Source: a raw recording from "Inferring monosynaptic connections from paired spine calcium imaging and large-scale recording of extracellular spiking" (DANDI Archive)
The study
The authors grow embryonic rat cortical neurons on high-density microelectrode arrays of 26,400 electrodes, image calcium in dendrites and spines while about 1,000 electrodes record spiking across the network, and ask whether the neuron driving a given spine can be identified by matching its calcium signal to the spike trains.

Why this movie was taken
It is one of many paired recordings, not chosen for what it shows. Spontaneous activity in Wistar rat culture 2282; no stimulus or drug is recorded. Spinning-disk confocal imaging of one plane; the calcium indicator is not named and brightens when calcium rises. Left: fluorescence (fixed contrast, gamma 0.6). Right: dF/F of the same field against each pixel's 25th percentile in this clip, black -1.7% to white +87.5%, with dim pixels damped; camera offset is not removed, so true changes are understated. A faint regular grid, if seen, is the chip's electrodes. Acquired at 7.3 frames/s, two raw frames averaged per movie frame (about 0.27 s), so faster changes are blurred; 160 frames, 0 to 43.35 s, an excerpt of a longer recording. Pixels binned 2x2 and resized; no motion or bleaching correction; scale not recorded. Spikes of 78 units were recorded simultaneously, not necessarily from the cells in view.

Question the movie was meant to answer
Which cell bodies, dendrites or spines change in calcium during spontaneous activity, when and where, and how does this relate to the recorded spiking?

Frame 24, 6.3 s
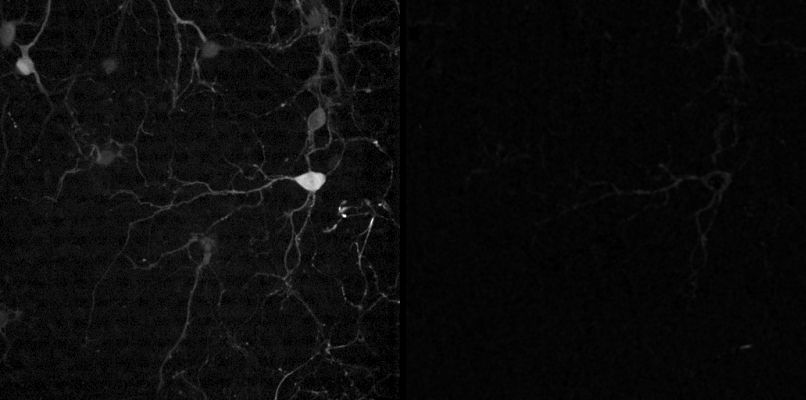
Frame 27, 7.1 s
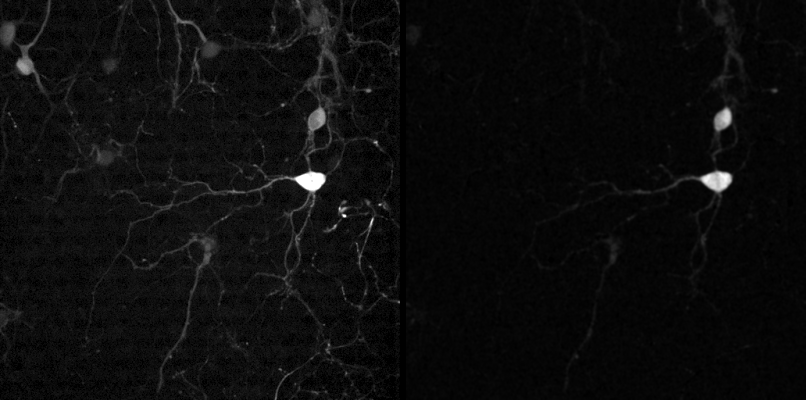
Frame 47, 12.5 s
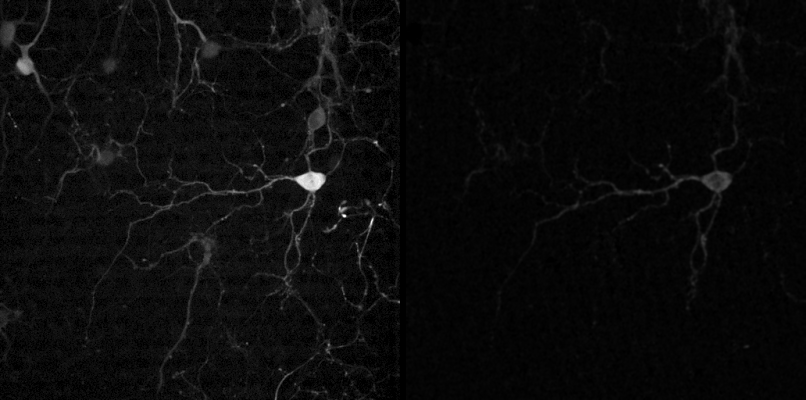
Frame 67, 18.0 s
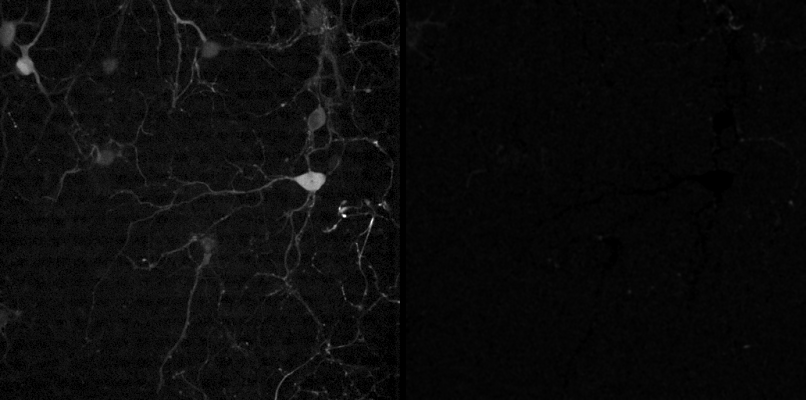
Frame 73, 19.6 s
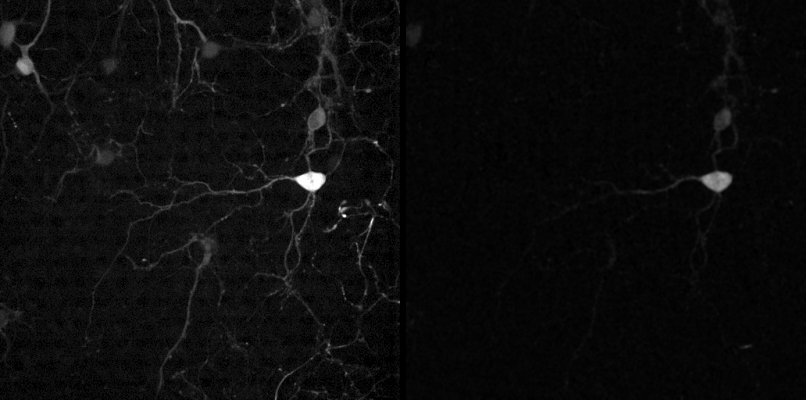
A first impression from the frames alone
The neighbour's large transients may follow a hidden rhythm of about 2.45 s with skipped beats. From the times in the notes, the neighbour fires strongly near 4.1, 6.5, 9.0, 13.9, 19.1, 21.5, 24.0, 26.2 and 28.6 s. These sit close to a grid of about 2.45 s. The two gaps (9.0 to 13.9 and 13.9 to 19.1 s) are each about two periods, and a volley that largely misses this neuron falls near each absent beat (11.7 and 16.1 s). The phase is lost in the quieter stretch after 29 s, and strong bursts then resume at 34.9, 36.5 and 38.7 s. The notes said the pace is not fixed because volleys can be about 1 s apart. A slow process in this cell or a subnetwork (afterhyperpolarisation, adaptation, synaptic recovery) could instead gate it while other volleys fall in between. The times come from the movie. The rhythm is my inference from few events, so chance or hindsight fitting is a real alternative.

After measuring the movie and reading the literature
Neuron's apparent beat mostly follows strong network volleys
A neuron that seemed to keep a 2.45-second beat with missed beats mostly fires when the brightest cell beside it also responds strongly (12 of its 13 events), and the beat is no better than chance once all 13 events are counted, although a stretch of regular spacing shared by the two cells remains unexplained.

What could not be tested comes first: the longer recording and the sorted units, which would decide the question, were not available, and the source paper could not be opened. One test went against my own first reading: strong network volleys, judged by electrode spikes, are not significantly periodic over the clip (R = 0.619, p 0.28-0.36).

The neuron above the brightest cell does produce large transients, and the nine listed ones sit close to a 2.45 s grid (R = 0.937). They are real signals from an unsaturated, steady soma. The list omits a large event at 2.45 s. With all 13 events R is 0.683, matched by 15-25% of surrogates, where a true clock with modest jitter would give about 0.94. Three of the 13 are clearly off phase.

What best describes this neuron is whether the volley is strong locally. Large responses in the bright cell's dendrite accompany 12 of its 13 events and none of the 18 volleys it does not join; large electrode counts accompany 11 of 13 and 2 of 18. Those cut-offs were set afterwards, but left-out prediction agrees: 29 of 31 for the bright dendrite, 26 for volley size and 23 for the clock. This is association in one cell. It does not generalise to all cells: size separates responses well in 6 of 22 somata elsewhere.

The regular run is not fully explained. Surrogates that join volleys by strength alone match it only 2.0-3.5% of the time. Inside 4-29 s a fitted clock separates hits slightly better than size (AUC 0.986 against 0.944), and adding it to the bright-dendrite model improves likelihood a little. The bright cell's eight large responses there are also regular (R = 0.948), but they coincide with eight neighbour events, so they show that the spacing is shared rather than private, without proving its source. Given volley strength, no extra phase effect was found, though that test had few informative strata.

The weak 13.7 s volley recruits the neighbour and upper fibres; 12.6 and 14.6 s recruit the lower cell instead. Different subnetworks may be involved; this is inferred from three volleys.

Averaging two frames cannot create a 2.45 s rhythm, though that period is nearly nine frames and frame timing slightly sharpens it (0.953 against 0.937). A 43 s excerpt can easily make a short regular run look like a rule.

The nearest paper opened, PMC4815764, shows burst patterns with different subpopulations in cortical cultures. A private clock is unlikely (5%), a transient subnetwork rhythm possible (15%).

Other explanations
1. Slow gate or clock private to this cell: about 5%. For: items c-g of the explanation. Against: 12 of 13 events shared with strong bright-cell responses; 3 of 13 clearly off phase; 13-event test not significant; on-phase 11.6 s volley fails.
2. Transient rhythm or slow recovery of a subnetwork that includes both cells: about 15%. For: shared run R = 0.948 and 2.18-2.45 s autocorrelation in several structures. Against: not seen in electrode volley strength as a whole, absent in the left cell, lost after 29 s. Needs sorted units and the full recording; neither was available.
3. Recovery after the cell's own event as the sole gate: about 3%; as a contributor about 25%. For: shortest interval 1.8 s; 14.6 s fails 0.9 s after a response. Against: volleys at 11.6, 12.6, 31.6 and 42.1 s fail or nearly fail 2.5-3.5 s after one; accuracy 15 of 31 (0.484).
4. Volley types recruiting different subnetworks, as a contributor: about 40%. For: 13.7 s lights the upper fibres with the lower cell silent, while 12.6 and 14.6 s do the reverse. Against: three volleys picked after the fact; no test across all volleys.
5. Chance and choice of events alone: about 7%. For: omitted 2.45 s event. Against: selected-run p 0.01-0.05.
6. Imaging artefact as the source of the events: under 1%. Frame time could sharpen the apparent regularity: 2.45 s is 8.99 movie frames, and R is 0.953 on frame times vs 0.937 on electrode times, so the effect is small.

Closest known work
PMC4815764 (nearest; passages opened): rat cortical cultures; bursts recruit shared subpopulations in repeating patterns that recur periodically over long cycles (e.g. 195 s). Same: recruitment depends on burst pattern. Differs: timescale, no calcium imaging.
PMC1420316 (passages opened): cortical cultures with fixed, variable or bimodal burst sizes and often regular spacing. Same: mixed burst sizes and regular stretches. Differs: no single-cell calcium.
PMC3795681 (passages opened): cortical cultures under GABA-A block; burst intervals from facilitation, depression and adaptation. Same: slow recovery setting intervals. Differs: population level, drug.
PMC4846382 (passages opened): pre-Boetzinger models where low-excitability cells skip small bursts until recovered. Same form as the proposed gate. Differs: brainstem; spacing here is not whole-numbered across the clip.
Left as new: only one neuron's selective calcium recruitment in one 43 s clip; no new rule.

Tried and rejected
Clock on all 13 events (R 0.683, p 0.15-0.25). Clock added to volley size (no gain). Recovery time alone (15 of 31). Network-wide cadence from electrode strength (p 0.28-0.36 over the clip): an earlier claim of mine that the cadence belongs to the network is withdrawn. Same-culture movie 297: strong-volley intervals median 2.1 s, CV 0.15, at a cut-off I chose and with no surrogate test, so not used as proof. Drift, duplicates and soma saturation; the bright cell's soma does saturate, so its unsaturated dendrite was used. An ROI meant for the neighbour's dendrite overlaps a bright-cell dendrite and was dropped. Other-movie periods with p 0.008 (297, dim cell), 0.022 and 0.032 (311), uncorrected among 22 tests, not accepted. The 9.1 s row of a check is distorted by its baseline and not used.
Not run because data were missing: longer-recording autocorrelation, unit-level phase-locking, source-paper check.

